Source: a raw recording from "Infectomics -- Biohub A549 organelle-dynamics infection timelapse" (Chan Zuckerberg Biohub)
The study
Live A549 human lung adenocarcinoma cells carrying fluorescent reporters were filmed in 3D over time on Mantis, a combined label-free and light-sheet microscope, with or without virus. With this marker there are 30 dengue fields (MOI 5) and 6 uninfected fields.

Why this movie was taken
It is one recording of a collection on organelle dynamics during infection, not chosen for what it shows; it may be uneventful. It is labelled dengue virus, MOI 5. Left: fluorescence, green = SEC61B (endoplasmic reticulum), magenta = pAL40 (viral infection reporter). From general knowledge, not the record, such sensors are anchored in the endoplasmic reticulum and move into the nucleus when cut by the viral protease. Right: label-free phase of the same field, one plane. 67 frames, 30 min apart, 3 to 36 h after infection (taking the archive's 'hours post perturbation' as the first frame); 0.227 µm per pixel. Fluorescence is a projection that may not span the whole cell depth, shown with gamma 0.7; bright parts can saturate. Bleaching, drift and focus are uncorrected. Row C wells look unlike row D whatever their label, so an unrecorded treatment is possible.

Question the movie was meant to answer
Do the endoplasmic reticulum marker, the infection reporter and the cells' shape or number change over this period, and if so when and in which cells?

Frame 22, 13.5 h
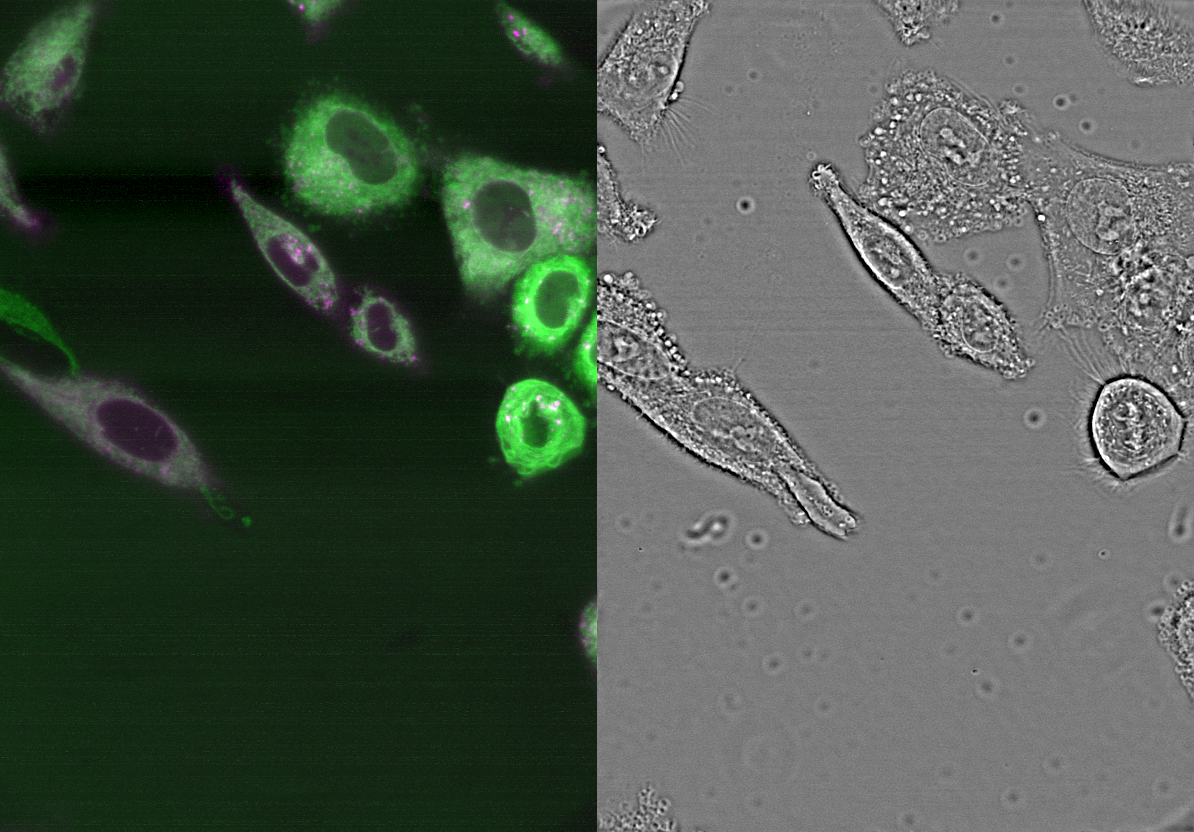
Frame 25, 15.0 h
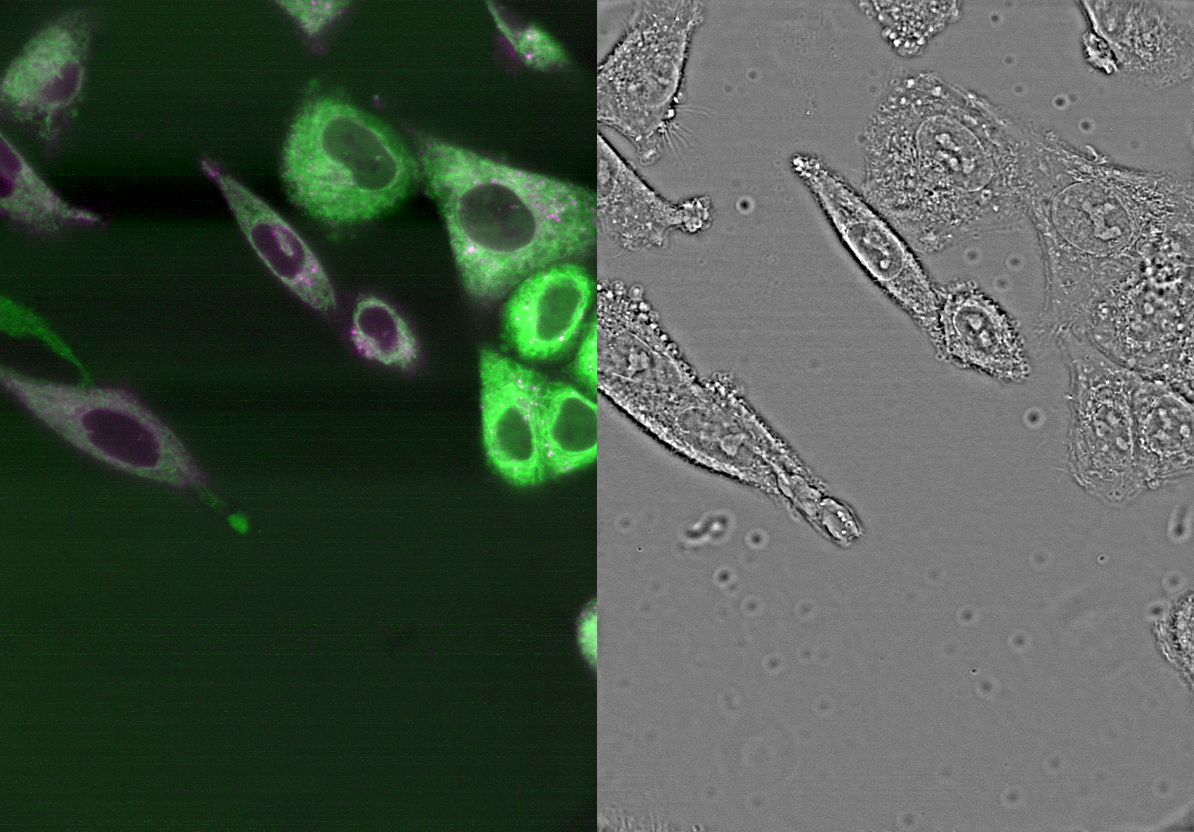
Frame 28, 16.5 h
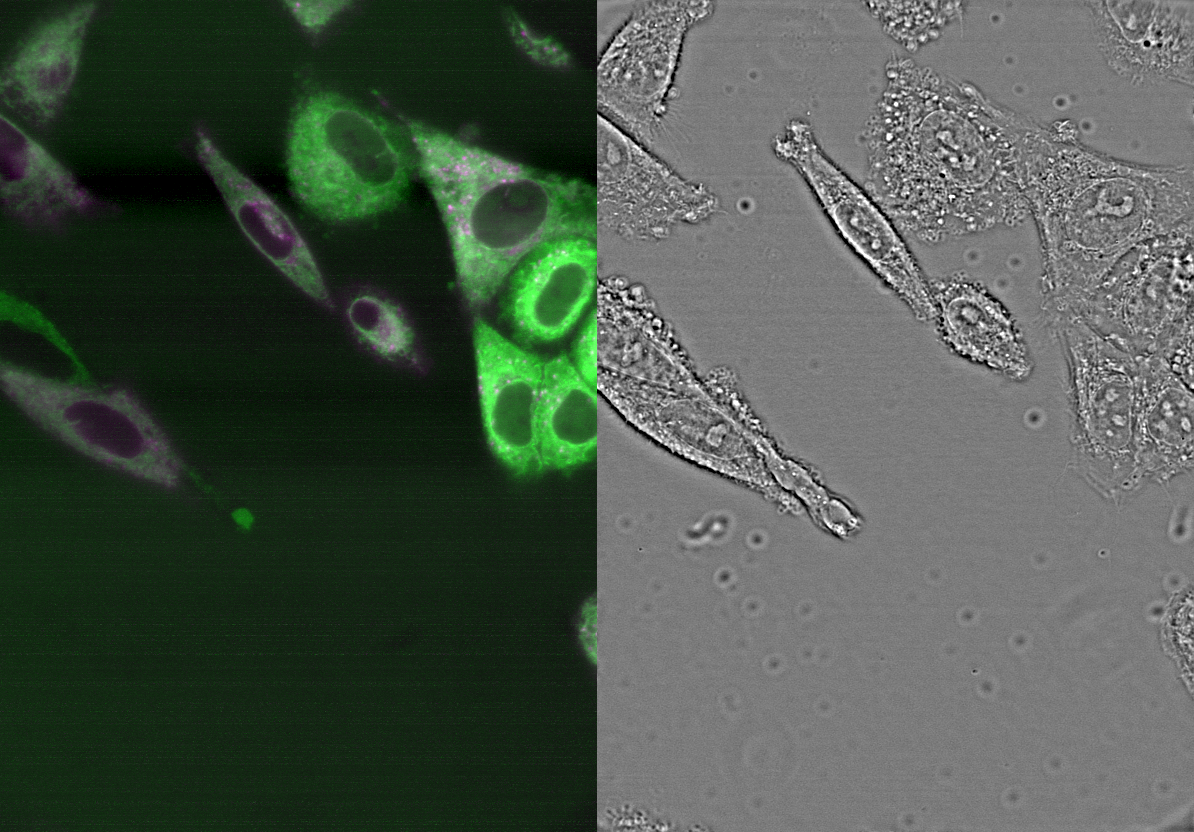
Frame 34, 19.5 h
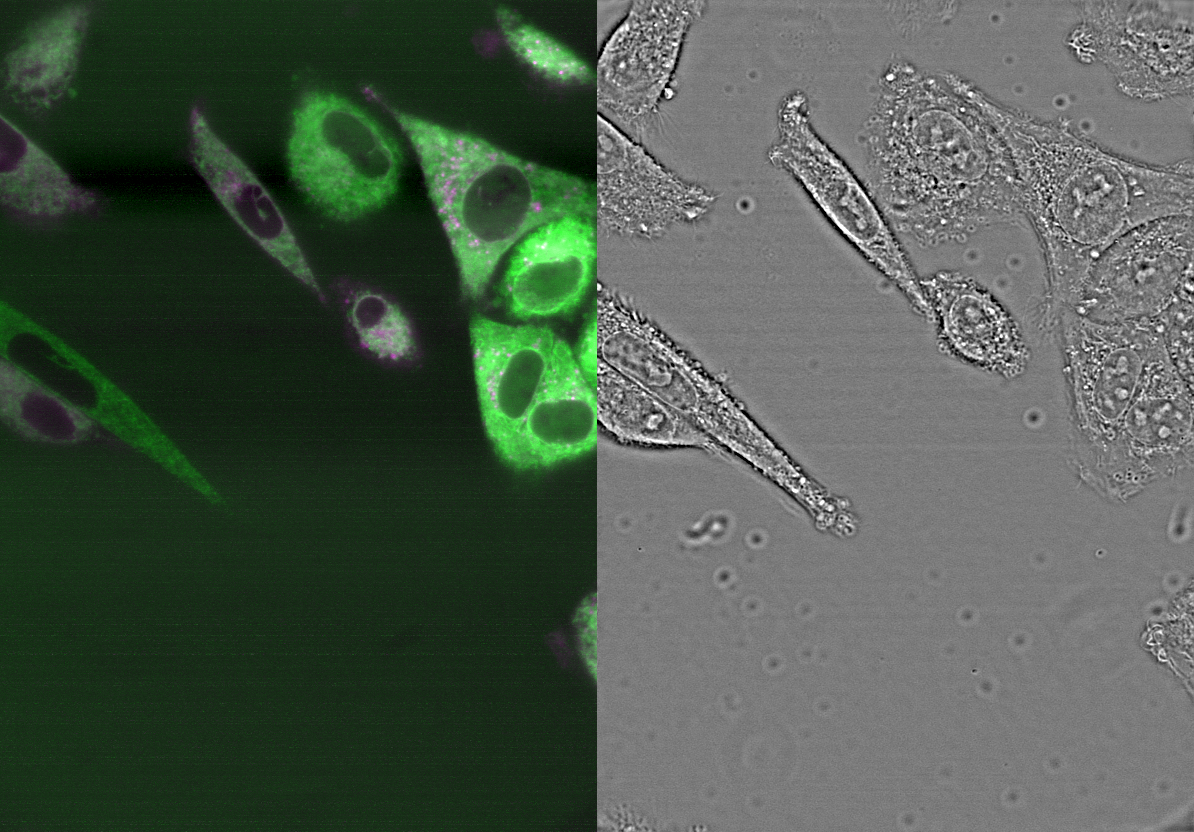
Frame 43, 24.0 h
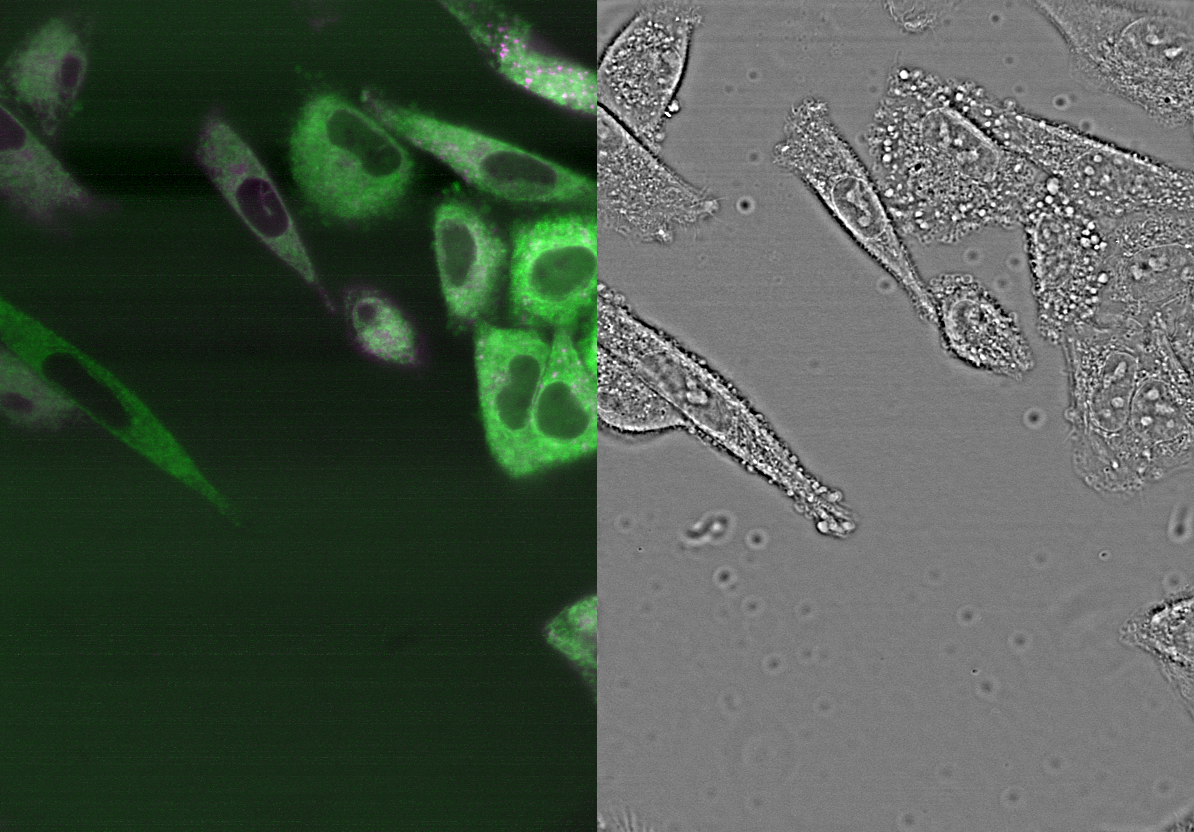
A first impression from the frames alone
A post-mitotic nuclear cleft narrows into a thin, hooked SEC61B line that persists to the end. Frames: from about 13 h the re-formed nucleus curves around a broad ER core. The core narrows between 15 and 19 h to a thin, hooked line inside the nuclear outline, and this is still there at 36 h. Established: nuclear envelope can infold into the nucleus and carries SEC61B because it is continuous with ER. Inference: ER or organelles trapped during reassembly may have been remodelled into a stable infolding. The stepwise change from cleft to thin fold in a single live nucleus is the informative part. A groove in the nuclear surface seen in projection would look similar.

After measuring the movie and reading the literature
A nuclear cleft shrinks into a lasting line
In one daughter cell of 14 daughters followed, the new nucleus curved round a broad pocket of cytoplasm after division, and about six hours later this pocket narrowed within about one and a half hours to a thin, forked membrane line that lasted the remaining 17 hours of filming.

The decisive tests could not be run: there is no z-stack and no centrosome, Golgi or lamin marker. The account below rests on one cell and a projection.

When an animal cell divides, the nuclear envelope rebuilds from endoplasmic reticulum, and the new nucleus is often dented. Usually the dents smooth out. In one of 14 daughters followed, the dent became a thin membrane line that outlasted the recording.

The mother rounds at 11.0 h and has divided by 11.5 h. In the upper daughter the nucleus curves round a broad SEC61B-bright core. From 13.5 to 18 h this core is 12-17 µm2 in 8 of 10 frames and about as bright as cytoplasm. By 19.5 h it is 6.6 µm2, and from 19 to 36 h it stays at 4.4-10.8 µm2 in 35 of 35 frames. The change the first reader saw is real, but is a step rather than slow narrowing. The line is forked and appears in both channels in all 36 frames from 18.5 h, though that detection lacked a blank-nucleus control. Widths overlap between the two periods at some frames.

Magenta particles lie over the cleft until about 17.5 h and cluster at the nucleus's upper pole from 18-19.5 h. Core magenta falls as pole magenta rises. This is weaker than it looks: the core loses green in parallel, its magenta/green ratio stays near 1.0, the pole had begun to brighten earlier, and the lower pole also lost magenta. Particles were not tracked. That they mark a perinuclear organelle cluster is inference; that their exit let the cleft close is untested.

The projection could have produced part of this. A groove above or below the nucleus would look like a line, and a rotating nucleus could show the same cleft edge-on. Seventeen hours of constancy make pure rotation less likely, but do not separate groove from infolding. Frames 26-27 show that the cleft opened to the side, so its contents were not sealed in.

Nothing links this to dengue. The reporter stays out of this nucleus. In an uninfected well one daughter's wide gap thins to a lasting septum, but that may be two nuclei pressed together, and its inner line disappears by frame 55. The other 12 daughters, including the sister, smoothed, stayed kidney-shaped, or formed paired or multiple nuclei.

The record has no paper. That intranuclear channels are unresolved invaginations from reassembly is already a printed hypothesis (Fricker 1997, cited in PMC9243388); formation in interphase is also reported. What remains new is one live time course, worth checking in the original z-stack.

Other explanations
1) Groove on the upper or lower nuclear surface, seen in projection: for, the cleft's view changes (enclosed at frame 24, open to the side at frame 27) and the line is dimmer than cytoplasm; against, thin line with clear nucleoplasm on both sides in 36 frames. Not excludable without z; about 0.3. 2) Nuclear rotation or focus change presenting the same cleft edge-on: for, nucleus turns, widths overlap between periods (frames 24, 27), other organelles shift then; against, core area stays below 11 µm2 for 17 h and the puncta lie elsewhere; about 0.15. 3) Lobed or twin nucleus pressed together: fits C2_0000 better than this single outline; about 0.03. 4) Dengue effect: reporter not nuclear here, look-alike is in an uninfected well; about 0.01-0.03, untested statistically and not exclusive of the above. 5) Bleaching or threshold artefact: core is measured relative to cytoplasm and is seen in both channels; about 0.02.

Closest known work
Nearest opened: PMC9243388, review; cites Fricker et al. 1997 for the hypothesis that intranuclear channels are invaginations incompletely resolved during envelope reassembly, and describes centrosomal/microtubule pushing and contact with nucleoli. Same: origin at mitotic exit, cytoplasmic core, nucleolar neighbourhood. Left as new: one live time course of such a cleft narrowing in a step and then lasting, with puncta relocating at about that time; the passages read do not show this, but Fricker 1997 was not opened. PMC5547041 (opened): time-lapse shows such structures can form in interphase without mitosis; alternative route. PMC6929123 (opened): hormone-induced invaginations and loss without mitosis. PMC13327547 (opened): progerin cells become lobulated on division; clefts and tubular infoldings described; progerin-driven. PMC4350100 (opened): YB-1 loss gives lobulated nuclei after mitosis through misplaced microtubules. PMC5362417, PMC10415338 (not opened, abstracts): late endosomes sit in nuclear envelope invaginations.

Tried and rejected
Gradual narrowing over 15-19 h: rejected, it is a step at 18-19.5 h. Infection effect: no support. Sealed-in ER island: disfavoured by side opening. General rule for cleft nuclei: rejected, 1 of 14 followed, plus one look-alike. Clean transfer of magenta from cleft to pole: not shown, because core magenta/green stays about 1.0 and the pole rise began earlier. Pole measurements before frame 24 are unusable because the hull mask failed (core n >3,900 px). The C2_0000 crop in a check lost the nucleus after frame 28; replaced by a check. Not run: puncta tracking, blank-nucleus control, blinded count of all divisions.

